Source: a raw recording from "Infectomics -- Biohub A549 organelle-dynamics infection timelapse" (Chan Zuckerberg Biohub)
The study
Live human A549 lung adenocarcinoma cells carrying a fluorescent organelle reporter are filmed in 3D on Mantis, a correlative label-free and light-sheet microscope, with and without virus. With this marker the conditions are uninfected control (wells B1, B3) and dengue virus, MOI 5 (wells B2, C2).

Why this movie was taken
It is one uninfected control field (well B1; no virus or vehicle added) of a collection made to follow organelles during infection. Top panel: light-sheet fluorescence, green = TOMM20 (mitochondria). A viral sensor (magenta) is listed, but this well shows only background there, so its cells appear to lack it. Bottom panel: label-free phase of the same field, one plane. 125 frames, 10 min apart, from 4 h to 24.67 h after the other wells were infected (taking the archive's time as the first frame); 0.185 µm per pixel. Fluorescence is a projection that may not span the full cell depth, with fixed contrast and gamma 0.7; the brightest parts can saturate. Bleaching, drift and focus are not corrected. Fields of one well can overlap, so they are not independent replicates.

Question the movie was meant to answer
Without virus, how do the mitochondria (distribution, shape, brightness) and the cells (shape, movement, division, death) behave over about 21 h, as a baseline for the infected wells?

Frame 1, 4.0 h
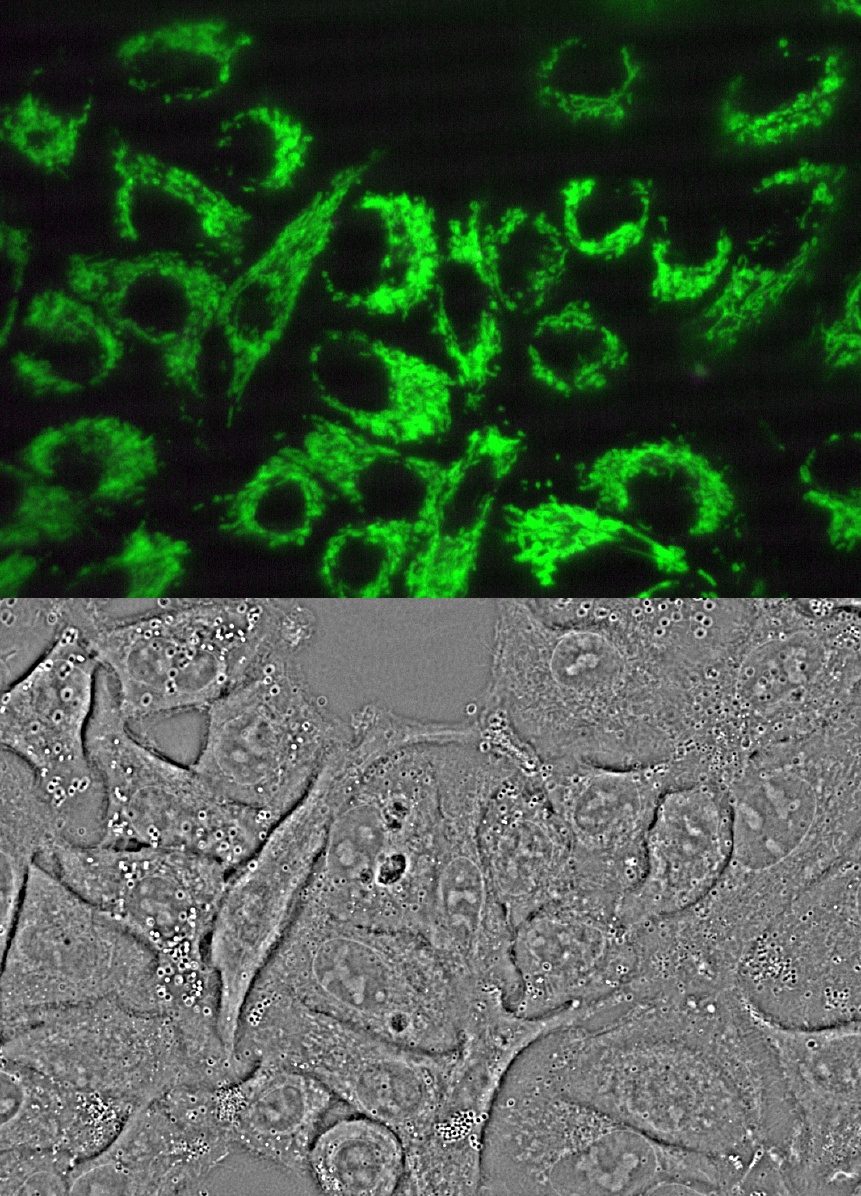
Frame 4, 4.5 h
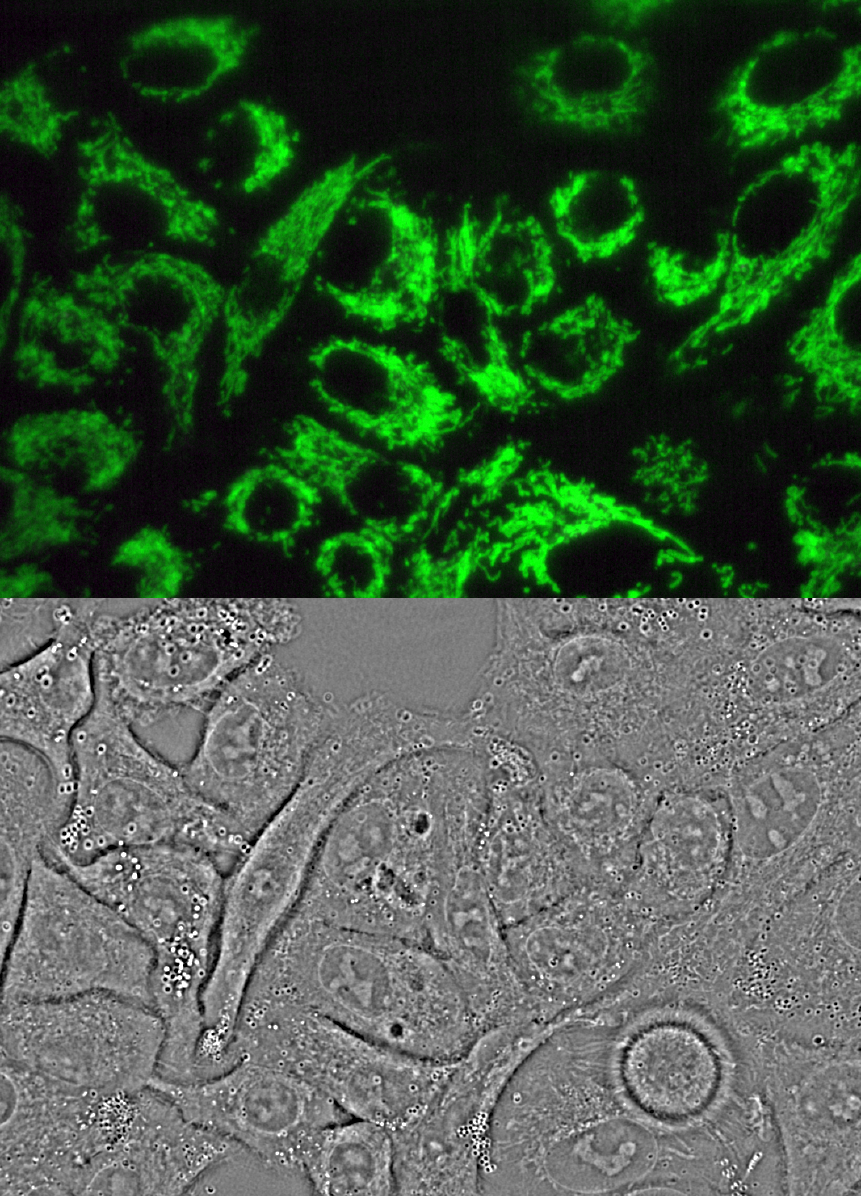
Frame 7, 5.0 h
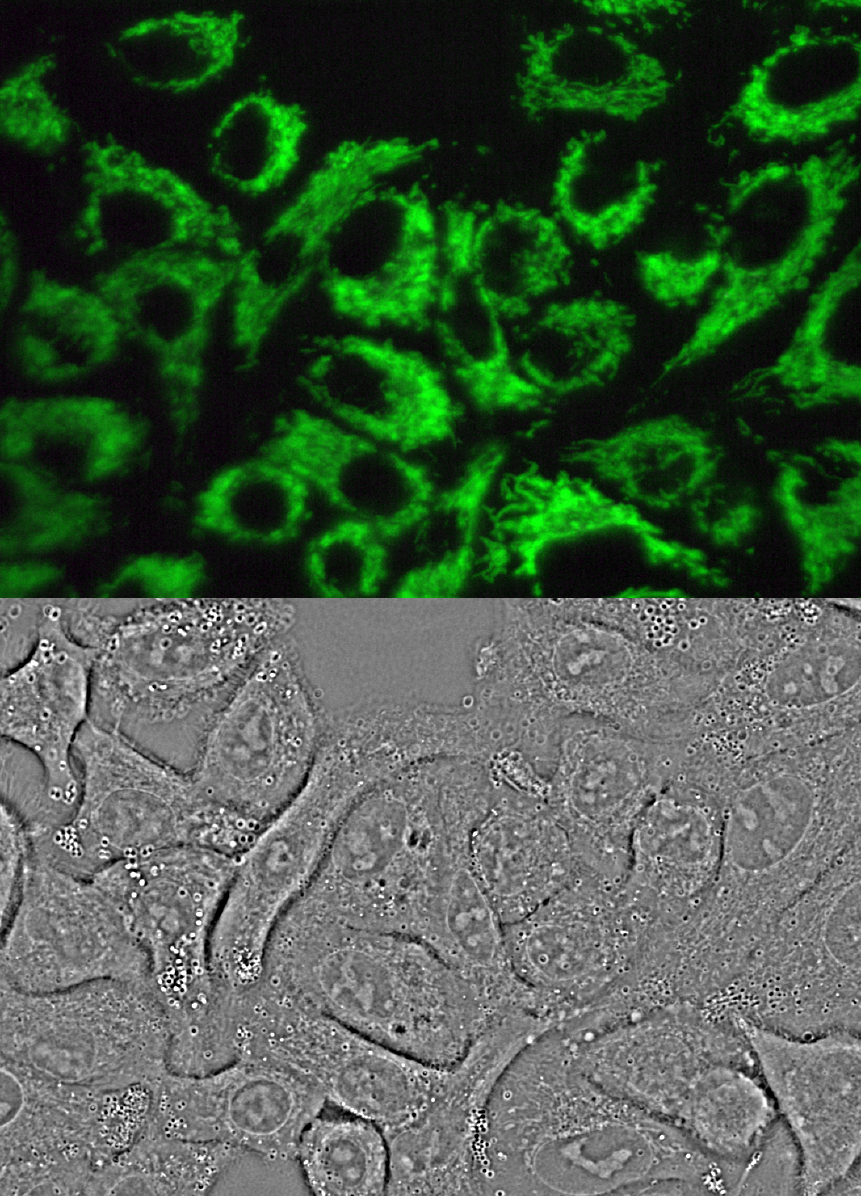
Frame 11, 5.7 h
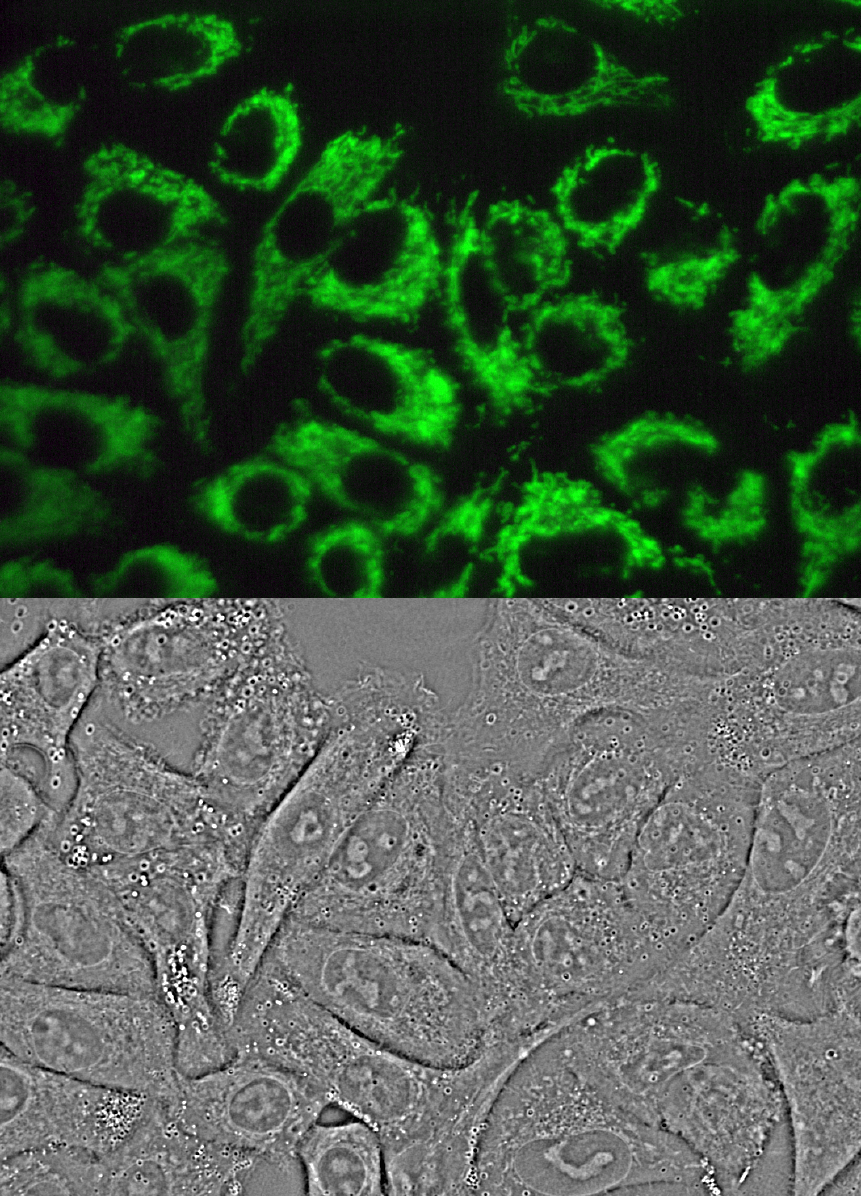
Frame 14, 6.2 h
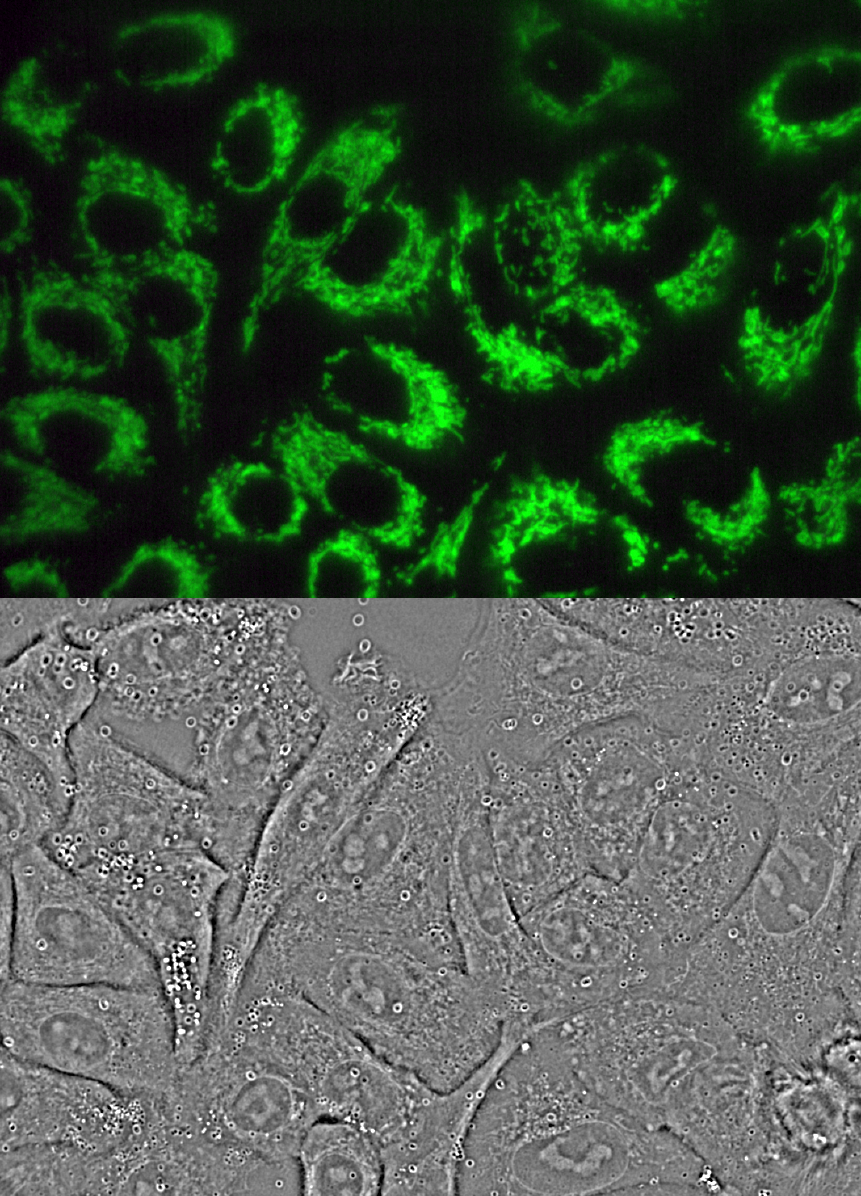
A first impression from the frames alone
Mitochondria shorten progressively in virus-free cells, even in a cell that has not divided. Seen: the lower-edge cell carries long, branching tubules at 4.5-7.5 h, shorter rods by about 12-14 h, and mostly dots and short rods from about 18 h, hours before it rounds at 24.5 h. Following this one cell rules out replacement by daughters with naturally short mitochondria. The summary's measurements show the same trend across the field (about 6 to 4 um) at similar sharpness, including in a sparser field of the same well. Inference: fusion and fission have shifted slowly, perhaps through light dose, nutrient depletion, medium acidification or reporter load. A dengue-linked length change would be misread without time-matched controls.

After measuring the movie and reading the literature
Mitochondria shorten overnight in filmed uninfected cells
In four films of virus-free lung cancer cells from two wells, thread-like mitochondria became on average shorter and more bead-like over 17 to 21 hours, clearly so in one large cell that had not divided, but the cause is untested.

The claim needs three things: a change in single undivided cells, survival at matched focus, and confirmation in raw 3D stacks. The third could not be tested. The cause was not tested either.

The mitochondria of these uninfected A549 cells change shape steadily. The clearest case is the large flat cell at the lower edge: long, branching tubules at 4.5-7.5 h, short rods by 13-15 h, mostly beads and small ring-like bodies by 18-23 h. It rounds only at the last frame. Its mean skeleton length falls from 5.5 to 3.4 um, and a blobness score more than doubles, at equal sharpness. Two other tracked cells, one in another well, end shorter and more beaded too, but their length falls only weakly with time. So blobness rises in 3 of 3 tracked cells and length falls convincingly in 1 of 3. One narrow cell kept aligned rods.

Across fields the trend appears in 4 of 4 uninfected movies from 2 wells, and holds when every frame is brought to the same sharpness. Blobness rose in 35 of 35 control tiles and length fell in 31 of 35. The change in main, 4.1 to 3.4 um, is smaller than the first reader's 6 to 4. Isolated objects did not shorten in main, so the number depends on the method.

Could processing have produced it? Bleaching and blur do not. The projection might, if tubules turn upright in crowded cells. The change in a very flat cell and in thin regions makes this less likely, but only raw stacks can exclude it.

A slow shift in the fission/fusion balance is a reasonable inference, not an observation. Swelling is not established, because width does not rise in every control and does rise in a dengue field. Light dose and ageing or crowded culture are the leading causes. The nearest paper opened shows light making mitochondria swell and round (PMC8161535). Acidification would act the other way in two other tumour lines (PMC11036092).

In the dengue well the early drift is present, then blobness levels off while controls rise further. This is one well, without identified infected cells, and mean length does not separate the groups. Earlier A549 work found impaired fusion with dengue (PMC4696832).

The archive reports no such measurement. What remains new is the time course in virus-free cells of this dataset: useful as a warning to match controls by hour, but a familiar kind of result. Decisive tests: end-point-only imaging, lower light, fresh medium, and 3D segmentation of tracked undivided cells.

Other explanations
1. Bleaching, defocus or noise: about 5%. Against: the trend survives matched sharpness in 4 of 4 controls, degradation tests, and flat brightness in one B3 field.
2. Replacement by daughters with short mitochondria: about 3% as the whole cause. Against: undivided cells, strong in 1 of 3. It may add to the field average.
3. Projection: tubules turning upright as cells crowd look like dots: about 10%. Against: strong in a very flat cell, and blobness rises in thin regions as much as or more than in dense ones. Not excluded without raw stacks.
4. Preparation for mitosis: about 3%; in the lower-edge cell short forms precede rounding by about 7-10 h.
5. Medium acidification as the specific driver: about 5%; acid medium lengthened mitochondria in two tumour lines (PMC11036092).
6. Reporter load: about 9%; signal does not increase over time except slightly in one B3 field (0.210 to 0.217), but constant overexpression is untested.

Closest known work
Nearest: PMC8161535 (opened, passages): strong illumination makes dye-stained mitochondria swell, round up and become hollow. Same: final shape in part. Differs: dyes and super-resolution light. Left as new: only the time course over many hours in unperturbed reporter cells of this dataset, with cause unknown.
PMC4696832 (opened, passages): A549 and dengue; fusion impaired, mitofusins cleaved, short mitochondria with the viral protease. Same cells and virus. Differs: no drift of filmed mock cells reported in the passages read; dengue fields here are not more beaded than controls late on.
PMC11036092 (opened, passages): acidosis elongates tumour-cell mitochondria; opposite direction.
PMC6277708 (not opened, abstract opening only): blue light and fission in retinal neuronal cells.
PMC12162348 (not opened, abstract opening only): galectin-8 gives fragmented and donut-shaped mitochondria.

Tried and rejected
Half-maximum width across all skeleton points: about 1.5 um everywhere, dominated by merged neighbours. Curvature and distance-transform widths: no trend, too coarse. Isolated-object length: flat in main, shorter in B3 001001 (2.18 to 1.67 um), longer or unchanged in dengue; selection admits different objects as networks break up. Isolated-object aspect ratio fell in 4 of 4 controls, but also in 1 of 2 dengue fields. Field-overlap test: weak positive control, so overlap between the B1 fields is unresolved. A check returned no output and was rerun as a check.

